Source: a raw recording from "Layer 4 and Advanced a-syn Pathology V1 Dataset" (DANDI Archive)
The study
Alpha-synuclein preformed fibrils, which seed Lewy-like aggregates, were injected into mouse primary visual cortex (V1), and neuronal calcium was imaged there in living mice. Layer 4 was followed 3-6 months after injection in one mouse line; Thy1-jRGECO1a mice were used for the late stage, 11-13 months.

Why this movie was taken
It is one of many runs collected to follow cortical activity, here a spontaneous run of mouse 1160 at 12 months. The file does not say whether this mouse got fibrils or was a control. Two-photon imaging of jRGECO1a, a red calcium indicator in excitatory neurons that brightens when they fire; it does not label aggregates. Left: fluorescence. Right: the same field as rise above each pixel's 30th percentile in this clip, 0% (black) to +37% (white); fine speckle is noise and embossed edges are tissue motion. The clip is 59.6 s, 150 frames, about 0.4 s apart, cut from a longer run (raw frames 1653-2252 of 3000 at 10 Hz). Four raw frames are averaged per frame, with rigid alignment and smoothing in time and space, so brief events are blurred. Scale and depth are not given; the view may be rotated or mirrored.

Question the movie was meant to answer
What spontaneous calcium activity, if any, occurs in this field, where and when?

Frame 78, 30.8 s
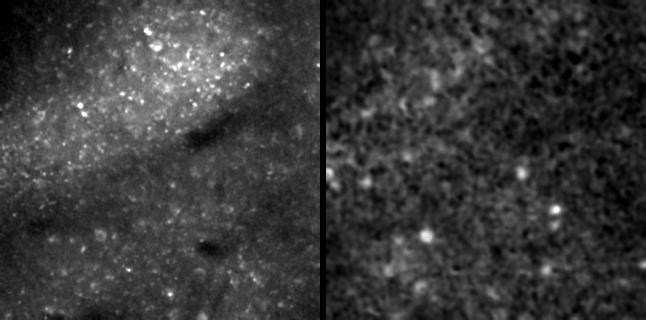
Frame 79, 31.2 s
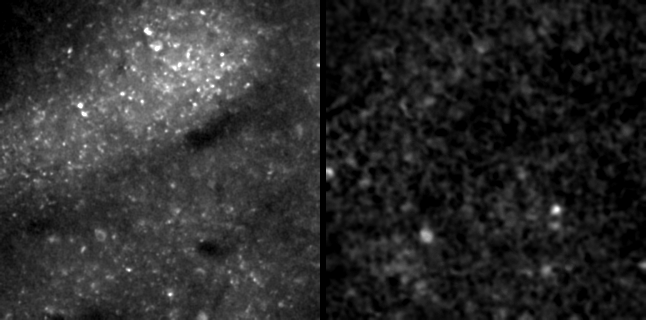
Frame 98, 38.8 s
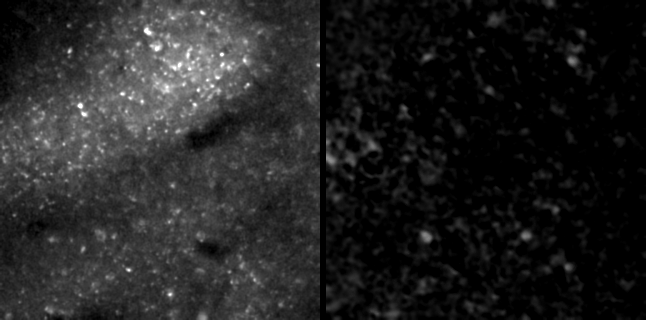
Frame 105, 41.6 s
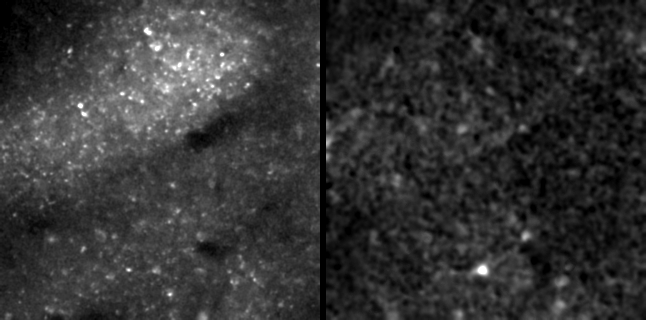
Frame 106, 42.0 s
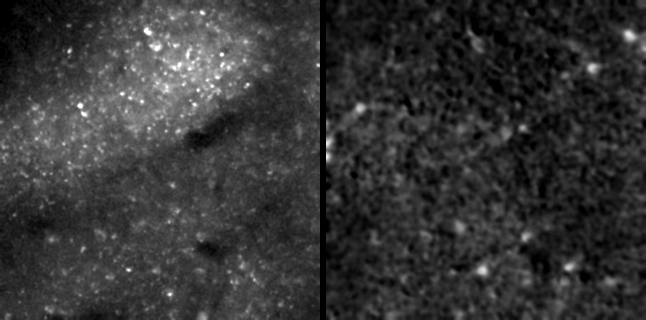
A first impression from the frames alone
One neuron stays raised for about 14 s, stops within 0.8 s, then misses every later burst. Seen: the cell joined several bursts from 8 s and was raised at every sampled moment from 26 to 40.4 s, through population events and the sparse period between them. It then fell to background by 41.2 s. In the sheets it does not clearly return in the events near 42, 46-49, 51-53 and 55-56 s, which recruit many other sites. Known: jRGECO1a decays in a fraction of a second, so a plateau this long needs repeated calcium entry. Inference: this looks more like a cell switching between an on state and an off state than one with a steadily lower threshold. Possible causes are persistent synaptic drive, intrinsic bistability followed by a long afterhyperpolarisation, early pathology, or a change of brain state that changes which cells are recruited.

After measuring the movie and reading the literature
Neuron dims partly, then responds weakly, cause unresolved
A neuron in mouse visual cortex was bright for about 15 seconds and then dimmed, but it dimmed in stages and still rose in 4 of the 6 later bursts, and a small movement of the tissue out of focus cannot be ruled out, so there is no good evidence that it switched itself off.

A tissue-focus explanation was not excluded, and the test that matters most went against my first reading. Components of structure outside the cell explain 84% of its trace and remove its 41 s step, well beyond shifted traces (maximum 0.58). They could reflect an axial shift or widespread weak activity. Bright, presumably inactive puncta explain much less: 47%, at the chance limit, leaving about a third of the step. In only 5 of 42 late frames could structure be matched to an on-state frame; the cell was dimmer in all 5. That favours activity without settling it.

What is seen is one soma. Its surround-subtracted signal averages 86 at 25-40 s and 52 after 43 s, a step of 34 against 0 +/- 2.5 at control spots. It was equally bright at 8-16 s. It ripples with neuropil (r=0.78 before 41 s). About 60% of its fall takes 0.8 s, the rest 2 s more. It then rises above the control 95th percentile in 4 of 6 later bursts and fails in 2. So "on, then off, then silent" is wrong; "weaker, less reliably recruited" fits.

Processing shaped the first impression. Averaging four frames plus 1-2-1 smoothing can fuse brief transients into an apparent plateau and blur the fall, though it cannot create a 15 s rise. Rigid alignment cannot correct axial motion. The right panel subtracts each pixel's 30th percentile; because this cell was high for much of the clip, that hides its weak later responses. A 60 s excerpt of 300 s contains two long raised periods, too few for dwell times.

Sharing is limited. Ten of 135 distant sites correlate above 0.5, but six correlate below -0.5; 3 survive removal of the field trace, at the edge of chance, and 0 survive removal of the static components. Two of 135 show the same on/off pattern by more than 1 SD. Only 71 of 135 step down at all. No field-wide switch is claimed.

Best reading, about even odds: real activity graded with slow network drive. Cause and mechanism are untested: there is no pupil, running or voltage record, and gain on neuropil fell from 2.31 to 0.82, which simple drive does not explain. Focus gets 30%, bistability 7%. Pathology has no support; treatment is unknown.

The nearest paper, PMC10089924, reports heterogeneous arousal coupling in mouse visual cortex. Nothing established here goes beyond it. Other movies offered no clean repeat: 4 of 678 sites had runs of 14 s or more, and static structure accounted for 52-84% of every run of 12 s or more.

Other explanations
1. Axial tissue shift producing much of the step, 30%. For: the PC3 results above; a brief PC1 dip (1.73 to 0.79) at 40.4-41.2 s and a PC2 fall after 41.6 s; adding the circular focus index raises R2 from 0.69 to 0.84. Against: bright puncta results, the 5 of 5 matched frames, PC1 back at 1.6 by 42 s while the cell stayed down, puncta median change 0.2% (5-95% -23 to +24%). My earlier 4% was too low. The on-minus-late soma image resembles the rise from the 24 s dip (r=0.95) and the early rise (0.82), which fits either reading.
2. A co-active subset with shared gain, 10%. For: 2 of 135 distant sites, (x=24, y=159) and (x=250, y=137), share the on/off pattern by >1 SD; the first has slow r=0.94. Without its own ring it gives r=0.56 against -0.31 to 0.14 at displaced spots. The negative displaced controls in a check were contaminated by the companion in their rings and are withdrawn. Against: 10 of 135 have r>0.5 but 6 have r<-0.5; 3 remain after removing the field (null max 2-3) and 0 after removing static components. A site at (x=5, y=159) gives r=0.42, no better than its displaced control of 0.45.
3. Private bistability with long afterhyperpolarisation, 7%. For: the abrupt first 60%, weak BIC. Against: graded values, neuropil-locked ripples, rises in 4 of 6 later bursts. Untestable without voltage.
4. Neuropil contamination or bleaching, 2%: control spots show no such step.
5. Early synuclein pathology, 1%: treatment unknown, no label.

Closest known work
PMC10089924, opened by passages, nearest: in mouse visual cortex a population component tracks pupil diameter and captures heterogeneous single-cell responses to arousal. Same: slow, unequal modulation of neurons. Differs: arousal measured there, not here. Left as new: nothing established; a joint drop in gain in a subset would be the untested remainder.
PMC8643497, opened by passages: increased spontaneous activity and synchrony in layer 2/3 somatosensory cortex 9 months after striatal fibrils. Differs: area, injection site, controls; no such plateau in the passages read.
PMC11630621, opened by passages: muscarinic plateau potentials lasting seconds in rat prefrontal slices. Same time scale only.
PMC6181368, opened by passages: Thy1-jRGECO1a half-decay 110-180 ms, so a 15 s rise, if calcium, needs repeated entry; also lysosomal accumulation.
PMC11785254, opened by passages: altered firing and coherence in sensorimotor cortex after fibrils; a different phenomenon.

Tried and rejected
Focus index from the 25-40 s image: circular. PC1/PC2 only: R2 0.12-0.13 and step about 30 left, which wrongly suggested focus was unimportant until PC3-4 were added. Fixed-gain integrator for the whole clip: R2 at most 0.72. Field-wide switch-off: rejected, 18 of 135 sites step down and 13 up by >1 SD. Displaced ring-subtracted companion controls: contaminated. Long-run screen: not free of motion. First script failed for a missing module.

